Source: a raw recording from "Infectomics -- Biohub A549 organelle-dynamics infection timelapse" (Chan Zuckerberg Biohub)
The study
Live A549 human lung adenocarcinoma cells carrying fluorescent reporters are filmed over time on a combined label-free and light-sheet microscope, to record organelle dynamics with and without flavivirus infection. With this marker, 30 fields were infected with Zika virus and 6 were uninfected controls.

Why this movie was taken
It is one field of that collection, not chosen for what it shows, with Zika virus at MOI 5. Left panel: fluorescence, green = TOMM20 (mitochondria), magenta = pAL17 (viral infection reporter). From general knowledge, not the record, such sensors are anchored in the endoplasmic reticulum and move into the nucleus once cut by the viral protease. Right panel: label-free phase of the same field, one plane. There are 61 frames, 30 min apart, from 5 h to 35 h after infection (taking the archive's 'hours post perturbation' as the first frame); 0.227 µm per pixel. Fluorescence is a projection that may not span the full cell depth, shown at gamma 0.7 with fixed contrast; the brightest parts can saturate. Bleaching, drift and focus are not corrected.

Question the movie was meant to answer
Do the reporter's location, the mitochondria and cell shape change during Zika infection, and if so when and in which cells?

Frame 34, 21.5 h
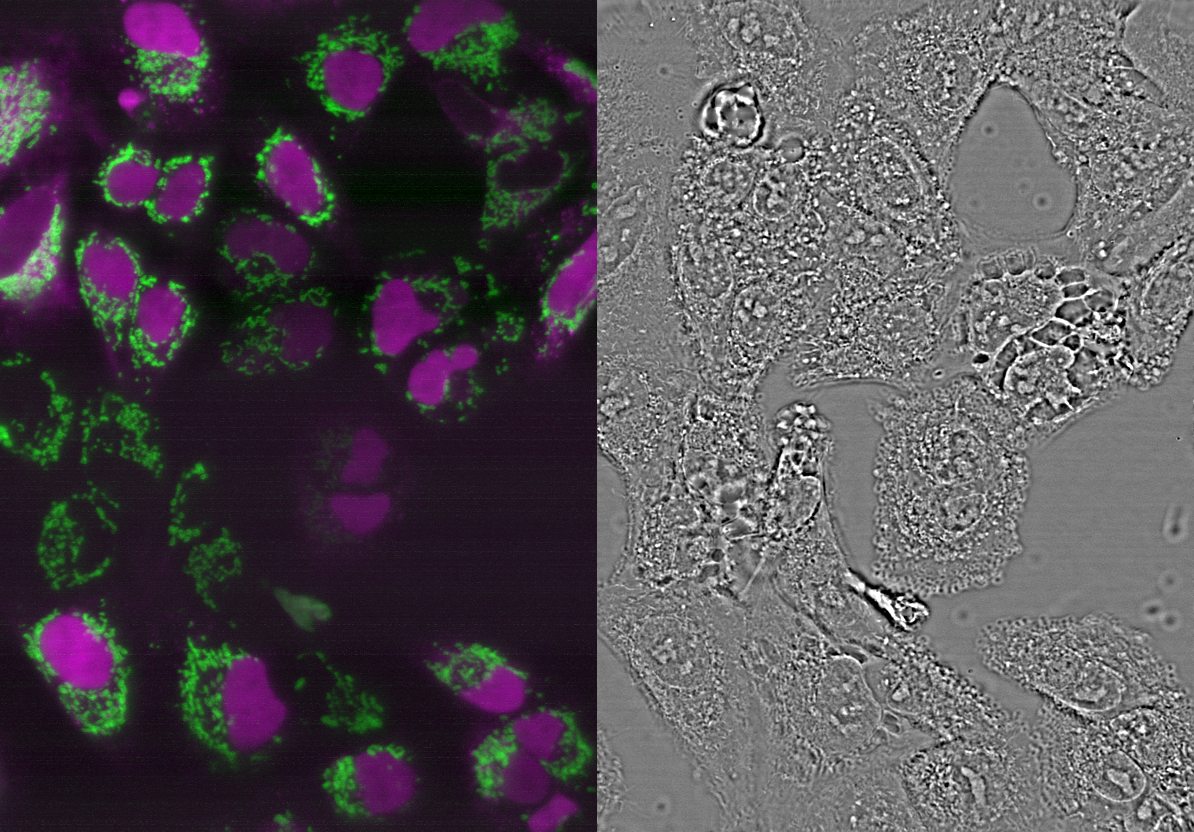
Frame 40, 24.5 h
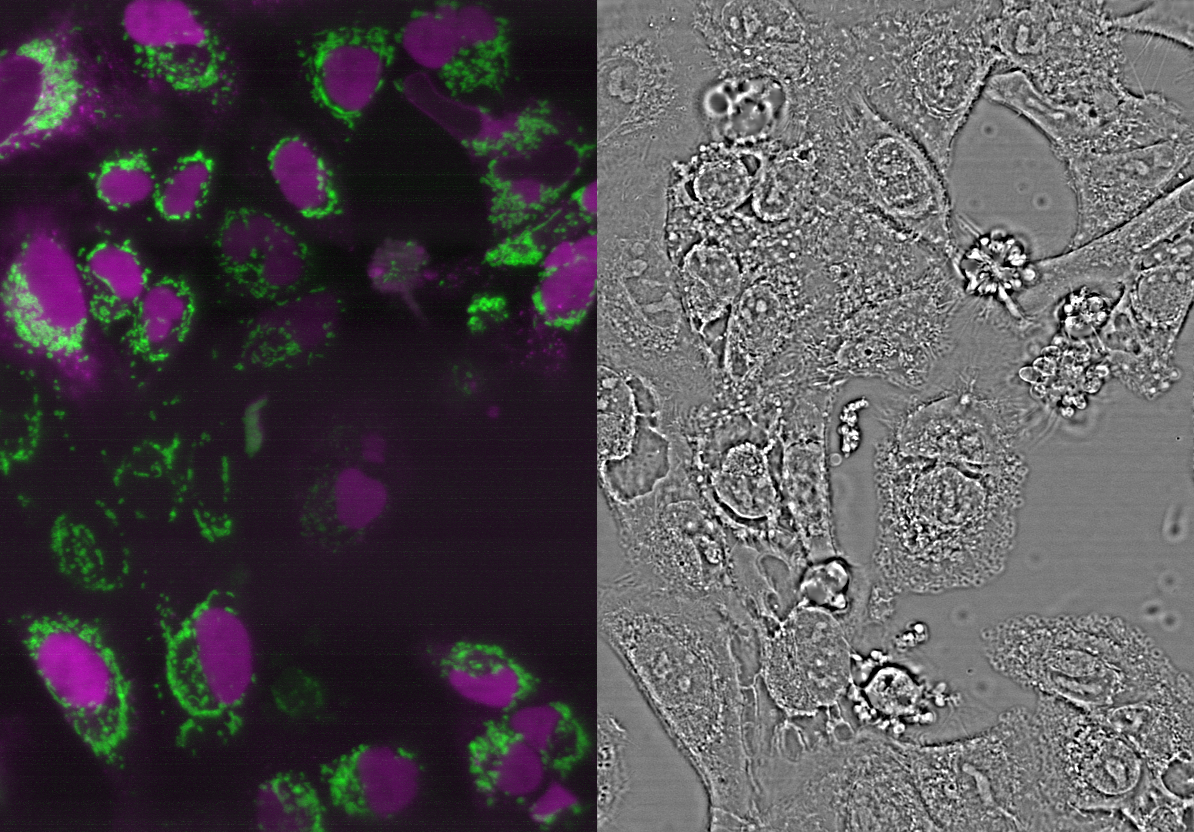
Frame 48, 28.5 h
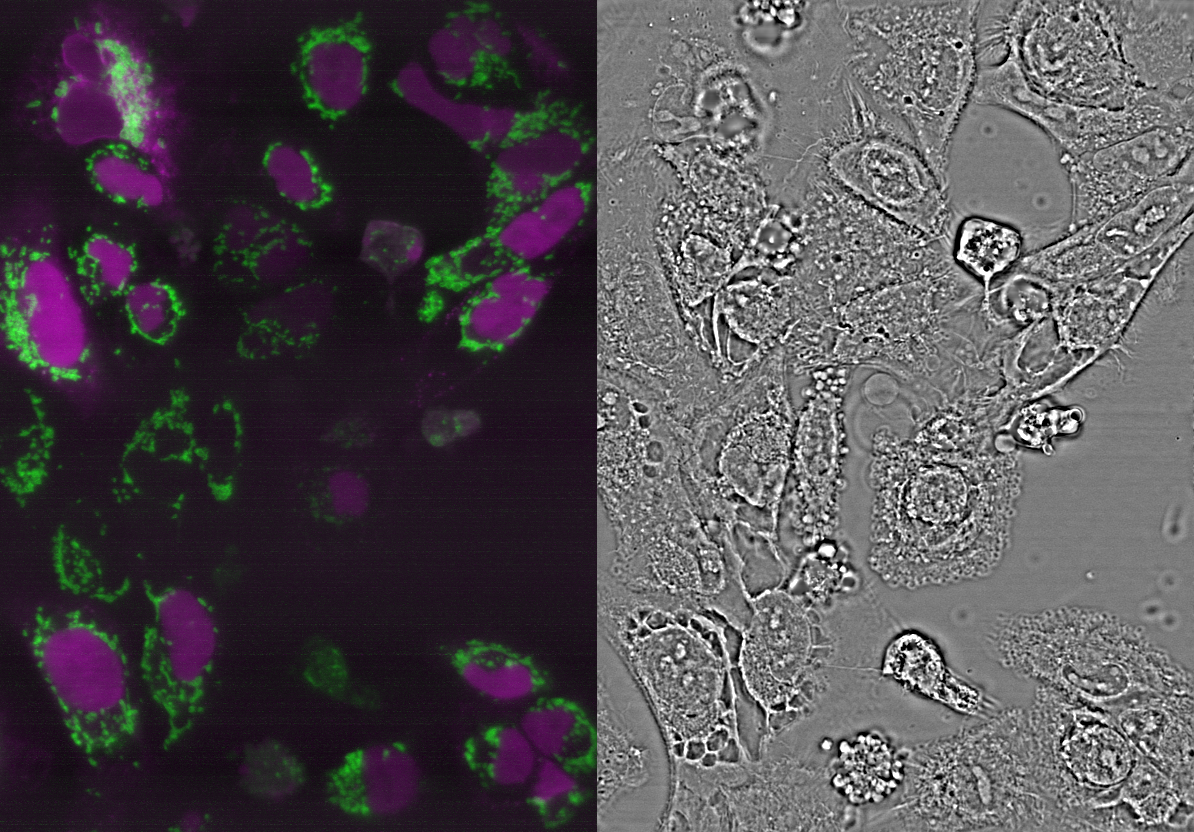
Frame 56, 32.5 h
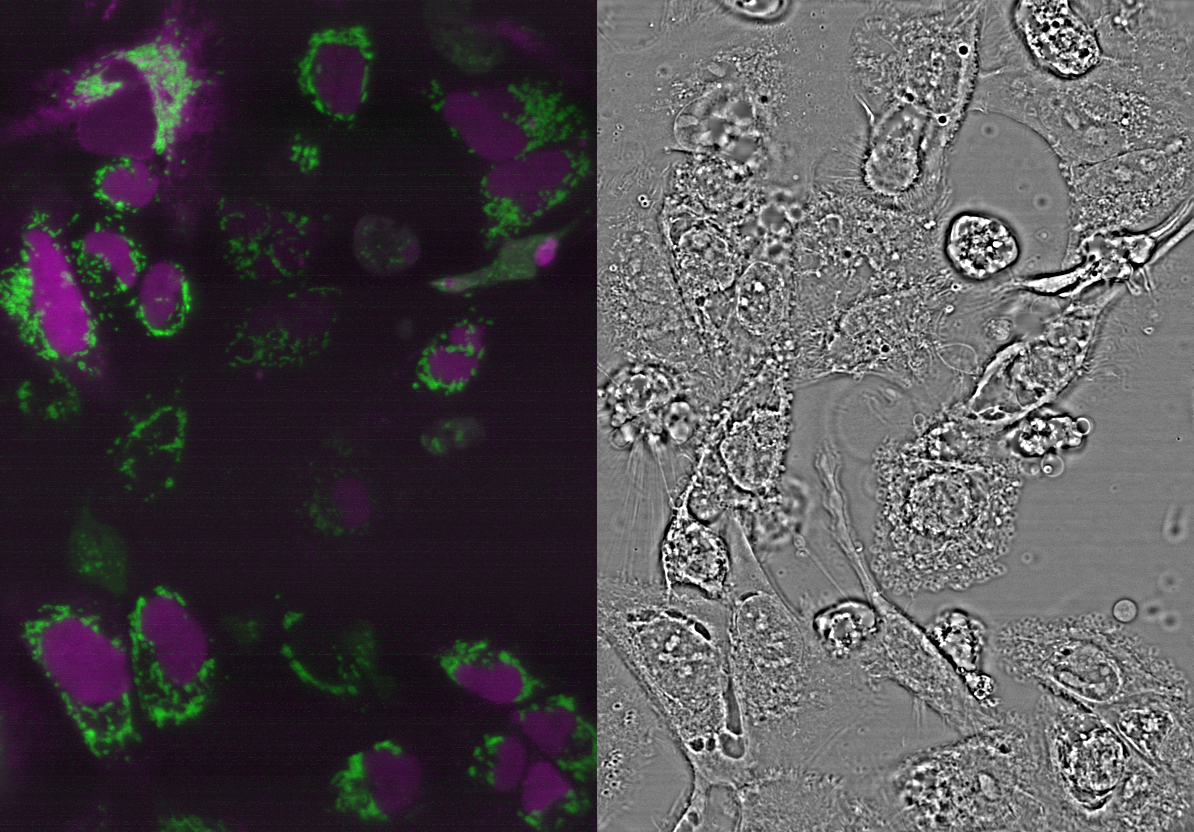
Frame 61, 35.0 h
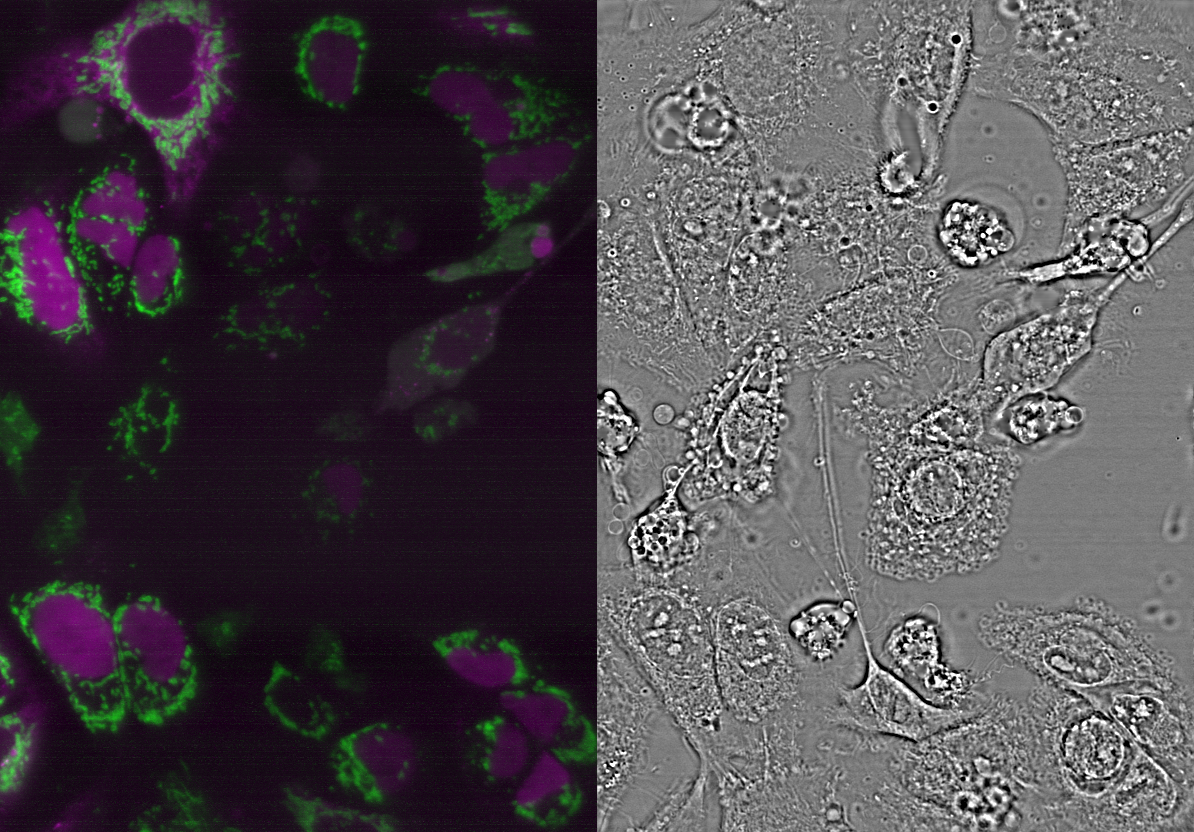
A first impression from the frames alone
A late, well-resolved reporter conversion next to a cell that does not convert. Frames: at about 21-22 h the left-edge cell has a nucleus dimmer than its TOMM20- and pAL17-rich cytoplasm. The nucleus brightens by 23-24.5 h and is intense from 25.5 h on, while the cytoplasmic reporter haze thins. Its dense mitochondrial network becomes discrete short pieces by about 28-31 h. The upper-left cell, also with strong expression of both markers, keeps a dark nucleus and threads to 35 h. The earlier notes do not follow this conversion. Inference: the shift can precede mitochondrial shortening by hours within one cell, and high expression alone does not fill the nucleus. The late onset could reflect a second round of infection or slow replication.

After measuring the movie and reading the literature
One of two likely sister cells converts late
In one Zika-infected film, two cells that probably came from a single division at about 11 hours differed: one moved its infection reporter into the nucleus about 12 hours later, while the other had not done so when the film ended.

What cannot be tested comes first. No stain for viral protein or RNA exists, so when either cell was infected, and whether the unconverted cell was infected at all, is unknown. My mitochondrial length measure failed its own check: it declines in the uninfected control too.

The reporter change is real in the one cell followed. In the left-edge cell pAL17 stays outside the nucleus until about 21.5 h (nucleus/cytoplasm 0.40-0.62). It exceeds equality at 23 h, 2 at 25.5 h and is near 6 at 35 h, while cytoplasmic signal falls about fivefold. The upper-left cell, with similar cytoplasmic reporter at 24 h, stays at 0.40-0.73 with a reporter rim around a dark nucleus. One control cell also stays below 1, though it drifts from 0.30 to 0.58. The projection can add overlying signal to a nucleus, and the field edge cuts the nucleus before about 21.5 h, but neither gives a doubling of nuclear signal alongside cytoplasmic loss.

Two parts of the first account need correction. The cell did not simply enter late: it is at the edge from 11.5 h. At 11.0 h one rounded cell with a plate-like row in phase sits there, and at 11.5 h two cells do. The two compared cells are therefore probably sisters; anaphase was missed and the upper nucleus is out of view for about 7 h. Second, the mitochondrial order is unsupported: short pieces and rings are visible before and during the reporter rise, and longer threads later.

The best explanation is ordinary viral-protease cleavage, detected late. Three of three other tracked cells crossed equality earlier, at about 8-15 h. Published A549 work with a similar Zika reporter shows first onset at 8-9.5 h, a converted fraction rising to 28 h, and cells that never convert. Late conversion beside non-conversion is thus expected, and unconverted labelled cells remain at 35 h in three of three other infected movies (by eye). Infection after division, slow replication and unequal inheritance all fit.

What remains new is small: one discordant pair of two informative pairs here. The other pair filled both nuclei within about 3-4 h (by eye). The unconverted cell could still have converted after filming. Two searches found no sister-resolved flavivirus reporter study. Counting sister pairs across all 30 infected fields, with end-point staining, would test it. The record reports no results.

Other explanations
1. L entered the field or came into focus. Against: at the edge in frames 14-61 with a dim nucleus beforehand; cytoplasm falls as nucleus rises. For: nucleus partly cut by the edge before about frame 34, so early values are less secure. Under 5%.
2. Bleaching, scaling or projection overlap. Bleaching is real (control cytoplasm 391 to 124) but cannot raise the nucleus. Projection can add overlying signal to a nucleus, but not a rise from 217 to 481 while cytoplasm falls. Under 3%.
3. Passive leakage or nuclear reassembly after mitosis. Against: about 10 h of dim nucleus between division and rise. For: the control cell's N/C also drifts up (0.30 to 0.58), though never above 1. About 3%.
4. U is infected but reports poorly. For: its nucleus is lobed and cleft at 26-34 h. Against: the mother also looked lobed or multinucleate at 7-10.5 h. About 20%; untestable here.
5. U and L are unrelated, or U was replaced while its nucleus was off field. For: 30-min sampling, nuclear gap at frames 24-38. Against: one rounded cell becomes two at the same place and labelled cytoplasm is at the edge throughout. About 20%.
6. Mitochondria shorten hours after the shift. Against: short pieces and rings exist before or during it, threads later. Length measure insensitive. About 10%.

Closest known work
Nearest opened: PMC5850402, a ZIKV NLS-GFP cleavage reporter in live A549 cells. Same: reporter enters the nucleus; the converted fraction rises until about 28 h then plateaus; some cells never convert; mock shows none. Differs: first onset 8-9.5 h at MOI 10; the text read follows no sister cells or mitochondria and names mitosis as future use. What is left as new: only one probable sister pair with discordant conversion.
PMC9640912 (opened at passages): DENV reporter in U2OS; nuclear signal rises per cell, half-maximum time given per cell (n=23). Same kind of kinetics; other virus; no sister pairs in passages read.
PMC7381349 (opened at passages): ZIKV raises mitochondrial fragmentation in fixed RPE cells; notes conflicting fusion/fission reports for DENV. No order relative to protease activity in passages read.
PMC7785723 (abstract only): ZIKV mitochondrial fragmentation after 24 h in neural cells.
PMC10539660 (abstract only): ZIKV NS4A and mitochondrial fission in trophoblasts.
PMC10374626 (abstract only): HSV-1 single-cell heterogeneity; sister cells not mentioned.

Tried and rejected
- Mitochondrial skeleton and object length: insensitive in packed cells, control also declines; it failed its positive control and is not used.
- Field red/green correlation: weak separation. The nuclear-region ratio separates better (control at most 0.74; B2, B3 and B4 each exceed 1 at some times) but fluctuates and drops below 1 at several later times.
- Field entry, focus, bleaching, saturation and projection overlap: rejected as the cause of L's rise.
- The control tracker picks the smoothest low-TOMM20 point, shifts between frames, and covers one cell only.
- Discordant sisters were not searched for in other movies.

